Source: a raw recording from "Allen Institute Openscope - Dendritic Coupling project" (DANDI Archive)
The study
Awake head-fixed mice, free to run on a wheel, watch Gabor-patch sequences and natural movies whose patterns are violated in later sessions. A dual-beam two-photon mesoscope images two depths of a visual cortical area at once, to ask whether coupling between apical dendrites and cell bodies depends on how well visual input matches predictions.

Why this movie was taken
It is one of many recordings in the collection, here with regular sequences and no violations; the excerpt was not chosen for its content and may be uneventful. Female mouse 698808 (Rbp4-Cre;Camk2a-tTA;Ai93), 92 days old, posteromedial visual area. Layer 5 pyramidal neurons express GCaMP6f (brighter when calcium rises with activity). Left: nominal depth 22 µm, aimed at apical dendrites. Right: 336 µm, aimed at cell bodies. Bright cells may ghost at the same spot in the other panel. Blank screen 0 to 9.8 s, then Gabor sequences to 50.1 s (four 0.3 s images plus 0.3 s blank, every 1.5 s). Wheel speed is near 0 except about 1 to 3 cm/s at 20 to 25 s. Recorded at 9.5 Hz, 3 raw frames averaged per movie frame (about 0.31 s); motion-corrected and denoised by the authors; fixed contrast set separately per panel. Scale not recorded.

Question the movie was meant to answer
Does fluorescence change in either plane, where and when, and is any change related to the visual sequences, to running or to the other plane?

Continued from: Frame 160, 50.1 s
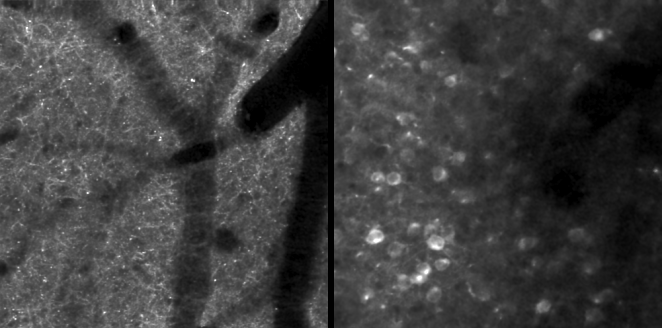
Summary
Layer 5 pyramidal neurons combine basal input at deep somata with input to layer 1 tufts; back-propagating spikes and dendritic calcium spikes can link the two. GCaMP6f shows sparse activity that passes from cell to cell, both on the blank screen (one of the adjacent pair from 1.6 to 5.4 s, another soma at 8.5 s) and throughout the Gabor sequences. Most somatic rises fade within one to two seconds, fitting bursts followed by calcium clearance. Tufts show local events and flashes spanning several branches at 14.8, 16.1, 17.3, 18.0, 20.8, 23.3, 25.5 and, most strongly, 38.1 s, with smaller ones at 43.2 and 47.3 s. Most of these begin within a frame of a deep signal elsewhere in the field. Scattered tuft puncta also brighten across the shallow plane as running starts and stay up until about 33.5 s, then fade together with several somata.

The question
Largely answered for where and when, partly for why. Fluorescence clearly changes in both planes. Visual drive: neither plane as a whole follows the 1.5 s cycle, and firing precedes the first Gabor (8.5 s). One cell is a probable exception: the large soma below the pair, whose five strong rises all begin in the fourth Gabor. Running: tuft puncta rise abruptly at 20.5 to 20.8 s and outlast the run by about 8 s. Many more gain signal than lose it, and in a later recording of this mouse similar puncta also tend to be raised around running, so arousal is likelier than depth shift alone; with one bout here, cause is not proven. Somata are not recruited as a group. The other plane: coupling is supported, not proven. Branches near the upper left edge and one small deep spot light in the same frames at 14.8, 16.1 and 18.0 s, but the spot also flares at 10.4 and 12.6 s alone. An upper-border soma shares two epochs with a tuft process (16.1 and 23.3 to 25.2 s) and bursts without it at 19.2, 29.6 and 32.5 s. Such one-way loss matches earlier work, where nearly all tuft events appear at the soma but about 40% of somatic events fade on the way up, regardless of locomotion [PMC6974354]. No branch is traced to a soma.

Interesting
1. Tuft signals often collapse before those of candidate somata (20.8 to 21.4 s, 25.5 to 25.8 s, 38.1 to 38.8 s). Thin branches may clear calcium faster, or the soma may fire on after dendritic spiking ends. The timing difference is clear, its cause is not. Tracing branches through a z-stack, then recording the soma electrically while imaging both, would separate these.

2. The large soma below the pair starts its strong rises at 12.3, 21.4, 37.8, 45.4 and 49.8 s, each 1.0 to 1.1 s after a sequence begins. It could prefer the fourth Gabor, or build up over the sequence. Confidence is moderate: chance alignment is below 1% even allowing for the other cells examined, but the cell was noticed afterwards and responds in few of 27 sequences. Many repeats, shuffled image order and omitted images would test this.

3. The tuft puncta and several repeatedly active somata fall silent within about a second near 34 s, long after the mouse stopped. Arousal may have ended then. Confidence is moderate for the shared timing, low for the cause, since a depth change could contribute to the puncta. Pupil tracking and a structural second colour to report depth would decide it.

